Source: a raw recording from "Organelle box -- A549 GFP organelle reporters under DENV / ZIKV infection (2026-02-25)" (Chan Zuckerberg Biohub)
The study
Live A549 human lung adenocarcinoma cells, each well carrying one GFP-tagged organelle marker, were imaged in 3D every 6 h on a spinning-disk confocal, in two uninfected wells, one Dengue-virus well and one Zika-virus well per marker.

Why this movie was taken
It is one of 18 uninfected control fields for this marker (wells A2 and B2; this one is A2), collected for comparison with infected fields. Nobody chose it for what it shows. Left panel: GFP-tagged MAP1LC3B, a marker for autophagosomes, as the archive's maximum projection, which may not span the whole cell depth; reduced in size, gamma 0.7, brightest parts can saturate. Right panel: label-free phase of the same field, one plane, reconstructed from brightfield. Scale 0.352 µm per pixel as given; no scale bar. Only 4 frames, at 0, 6, 12 and 18 h after the first; cells can move, divide or detach unseen between frames. Display contrast is fixed across this marker's movies. No correction for bleaching, drift or focus was added. Machine-predicted nucleus and membrane channels are not shown.

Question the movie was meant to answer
Without virus, how do the GFP-MAP1LC3B signal and the cells' number, shape and arrangement compare across the four time points, if they differ at all?

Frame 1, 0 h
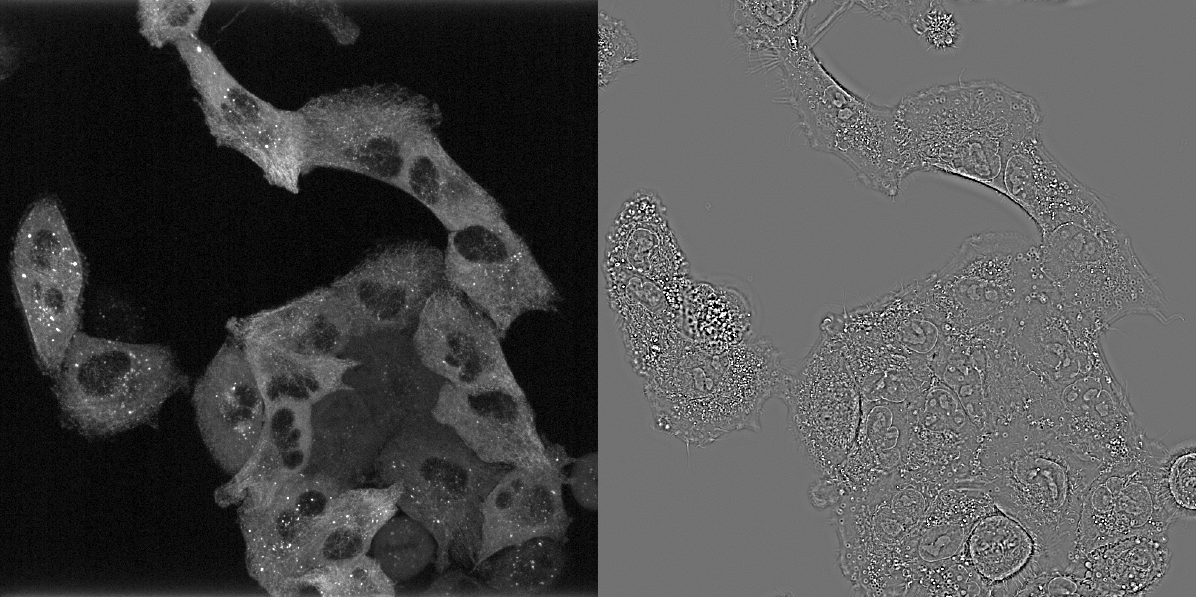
These A549 lung carcinoma cells carry GFP-tagged LC3B, which reports on autophagy, the pathway that wraps cytoplasm in double membranes and delivers it to lysosomes. In other work, unlipidated LC3 is spread through the cytosol, while LC3 conjugated to phosphatidylethanolamine marks autophagosomes as puncta; GFP dims once acidified in lysosomes. Puncta number therefore reflects formation minus clearance, not flux. Dengue and Zika viruses remodel membranes and engage autophagy, so this uninfected field sets the baseline.

At the start, the cells look to be in basal autophagy: most LC3B is diffuse in the cytoplasm and weaker in the nuclei, with a few to a few dozen puncta in many cells, often near the nucleus. Fine fibrous texture toward cell edges may be LC3B associated with microtubules, though the marker alone cannot show this. Expression varies, and flat cells inside the island are dim yet clearly present in phase.

The cells are adherent and cover about half the field, forming an island, a strand arching over open substrate with a smooth concave edge, probably under tension, and a small separate group. A round cell low in the island, about 23 µm across, is very probably in metaphase: a narrow band crosses its middle where LC3B drops by over a third, and phase shows dense material along the same line, as expected of aligned chromosomes. It still holds several small puncta. A second round cell, cut off at the field edge, may also be mitotic. A coarsely granular, nearly GFP-negative rounded cell beside the small group may be dying.

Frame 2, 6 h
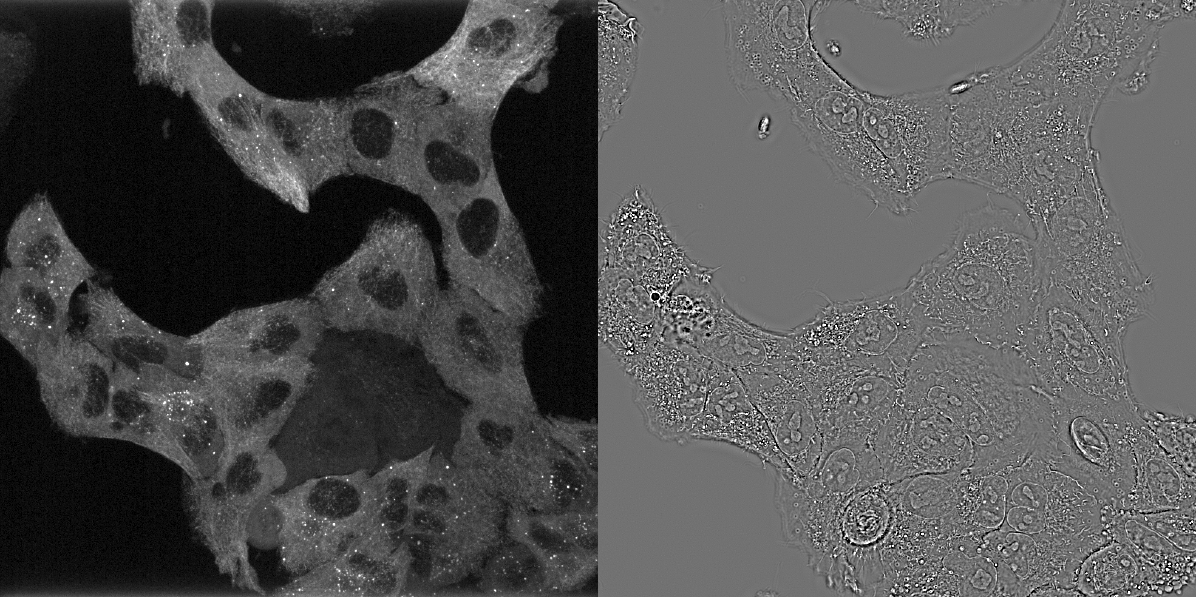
The cells are spreading and joining into a more continuous sheet, as motile, growing A549 cells tend to, and now cover nearly two-thirds of the field. The small group now connects to the island through a bridge of cells, and the strand meets brightly expressing cells that were not in view before, so migration from outside the field contributes. Smooth concave edges between attachment points fit contractile cells pulling on their contacts. More nuclei lie in and around the small group, though division and immigration cannot be separated across a 6 h gap.

The metaphase-like cell low in the island is no longer there, and a different round cell sits farther toward the island's edge. It is smaller (about 19 µm across) and its LC3B signal is well above that of the earlier one, so it is probably not the same cell displaced. It shows no chromosome plate, so it may be in mitosis but could instead be rounding up for another reason. The granular rounded cell has shrunk to coarse remnants among its neighbours, supporting death.

LC3B remains mostly diffuse, consistent with basal autophagy. The strand has fewer bright puncta, while cells in the new bridge hold clusters. Turnover or different sampled depth could explain this, so flux remains unknown.

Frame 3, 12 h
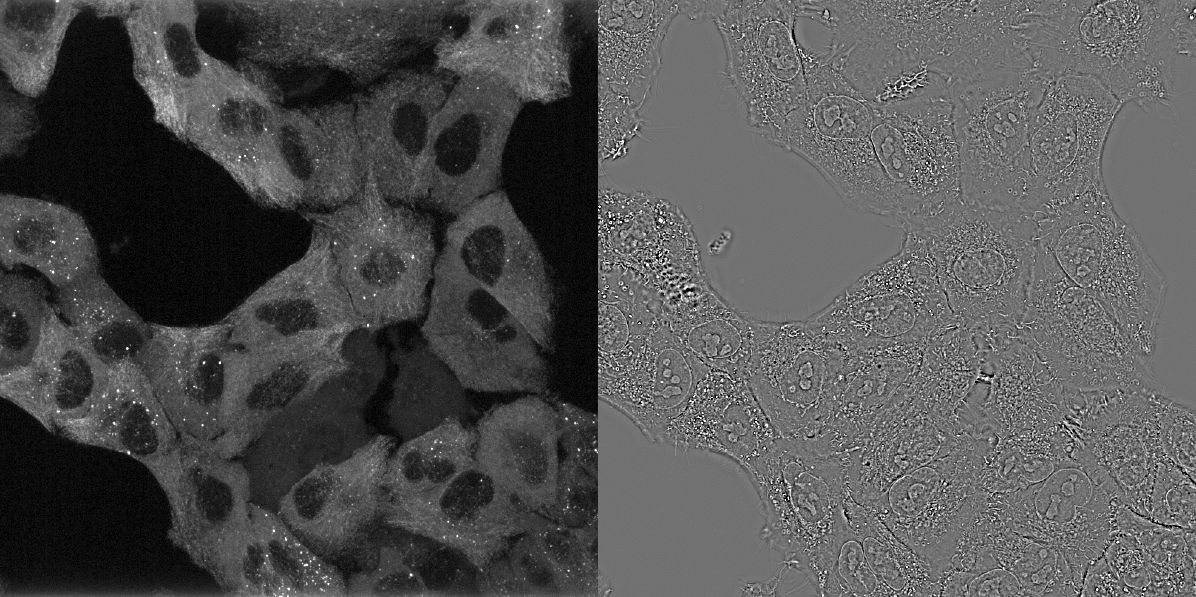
The cells keep closing gaps, and the island, strand and small group are merging into a monolayer over about three-quarters of the field. The cell that pointed into the cleft below the strand now meets the strand, whose edge has itself moved into the cleft, with a narrow, fibrous LC3B-bearing process reaching between two strand cells; protrusion followed by cell-cell adhesion probably drove this. A very broad, flat sheet of cytoplasm with no cell border visible inside it, perhaps one large cell, has spread from above across most of the opening behind the strand, while the remaining open areas keep smooth concave edges.

Within the island, the dim patch covers about the same total area as before but is now split by a narrow gap with almost no GFP. Phase shows smooth, wrinkled ground and a refractile fold in the gap, without the granular cytoplasm on either side, so the dim cells have probably pulled apart, leaving bare substrate or a very thin lamella between them. The round cell is gone; two close nuclei near its former site could be daughters, but they lie in puncta-rich cytoplasm like that of a cell already beside it, so they may not be.

LC3B stays mainly diffuse. The advancing cell has more distinct perinuclear puncta, while the bridge's dense cluster is now more scattered. This suggests autophagosome pools vary from cell to cell without infection, though sampled depth may contribute.

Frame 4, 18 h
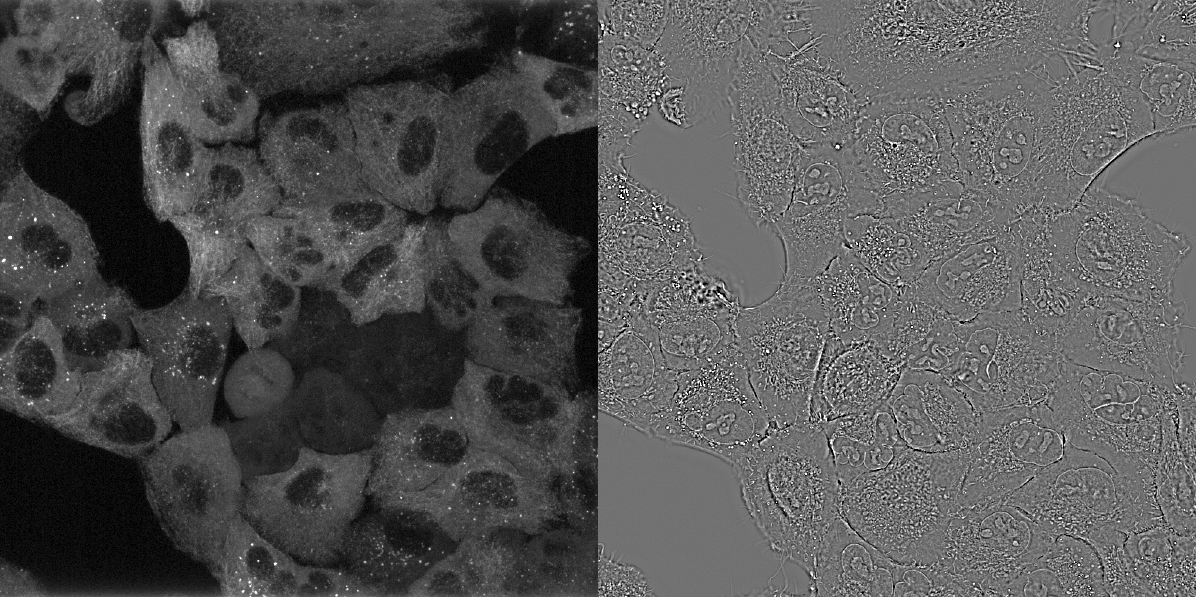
The cells continue to fill open substrate, now covering nearly nine-tenths of the field, and some are probably still dividing. A rounded cell beside the dim cells is probably in metaphase: a thin bar about 10 µm long, where LC3B drops by about a third, crosses it, as expected when aligned chromosomes exclude cytosolic LC3B, although phase shows no clear plate. Its LC3B is almost smooth, with hardly any puncta; other work finds that autophagosome formation is repressed in mitosis (PMC7138195), though rounding also changes the sampled depth.

The strand and island have joined across much of the cleft, and smaller, more tightly packed cells now occupy their junction, so division and migration probably both contribute. One of these cells shows several separate nuclear lobes or nuclei, perhaps from an abnormal division.

The nearly GFP-free gap has closed among the dim cells, whose nuclei are clear in phase, supporting low marker expression. Elsewhere LC3B remains mainly diffuse, with dense perinuclear puncta in a cell bordering the cleft. Across 18 h, the uninfected cells become more confluent without shifting toward puncta. Puncta per cell area instead fall by about a quarter after allowing for dimmer GFP, which could mean fewer autophagosomes per area or reflect focus and projection depth.

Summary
A549 cells form autophagosomes and clear them through lysosomes. GFP-LC3B reports this as diffuse unconjugated protein plus puncta where it is probably attached to autophagic membranes. At 0 h the cells formed an island, a strand and a small separate group, with mostly diffuse LC3B and varying numbers of puncta, often near nuclei. By 6 h, spreading and immigrating cells had bridged the small group to the island, and a granular, probably dying cell had been reduced to remnants. By 12 h an island cell had met the strand, and a broad flat sheet of cytoplasm had filled much of the space behind it. By 18 h a more continuous sheet covered most of the field, though open areas remained. A round cell at 0 h was very probably in metaphase and one at 18 h probably so; one at 6 h was possibly mitotic. Proliferation therefore likely joined migration in closing gaps. Puncta stayed heterogeneous, consistent with basal autophagy. Because puncta reflect formation minus clearance, flux remains unknown.

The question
Partly answered. Without virus, LC3B stays mainly diffuse in all four frames, with puncta varying between cells. Cell cover rises from about half the field to nearly nine-tenths, and nuclei counted by eye rise from roughly 30 to just over 40. The separate groups merge at 6 and 12 h, and cells are smaller and more tightly packed at the junction, though not across the whole field. Mean GFP in cells falls by about 15%. Bright puncta stay near 300 while cell area doubles, so their density falls by more than half at a fixed threshold, but only by about a quarter once the dimming is allowed for. Three other uninfected fields also show falling density, by differing amounts. In other cell lines, including HeLa, crowding reduces autophagosome number (PMC6063886), but bleaching, focus and projection depth could produce part or all of this trend. Division and immigration cannot be separated at 6 h intervals. Four of 18 control fields, some sharing a well, cannot establish the control range or show what infection changes.

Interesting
1. The round cell at 18 h has almost no LC3B puncta, whereas the metaphase-like cell at 0 h keeps several. Autophagosome formation is repressed in mitosis in other work, but existing LC3 puncta can persist for about 30 min, so LC3 is a poor readout there (PMC7138195). The two cells could differ in time since mitotic entry; confidence is low, with one cell each and changed depth on rounding. Full-depth imaging every few minutes with a DNA dye and an early marker such as ATG13 or WIPI2 would test it.

2. A patch of dim cells, with about half the field's typical signal, persists within the bright sheet in every frame. It could be a clone that lost or silenced the tag, or cells with low LC3B. Low signal is clear; the cause and shared ancestry are guesses. Lineage tracking, total-LC3B staining and sorting followed by genotyping would separate these.

3. Some cells appear to have lobed or multiple nuclei in every frame, including one at the junction at 18 h. Faulty division could produce this, perhaps adding to autophagy differences between cells. Confidence is moderate for the shape and low for the cause. DNA and lamin staining, plus frequent imaging through mitosis, would test it; puncta could then be compared with DNA content.

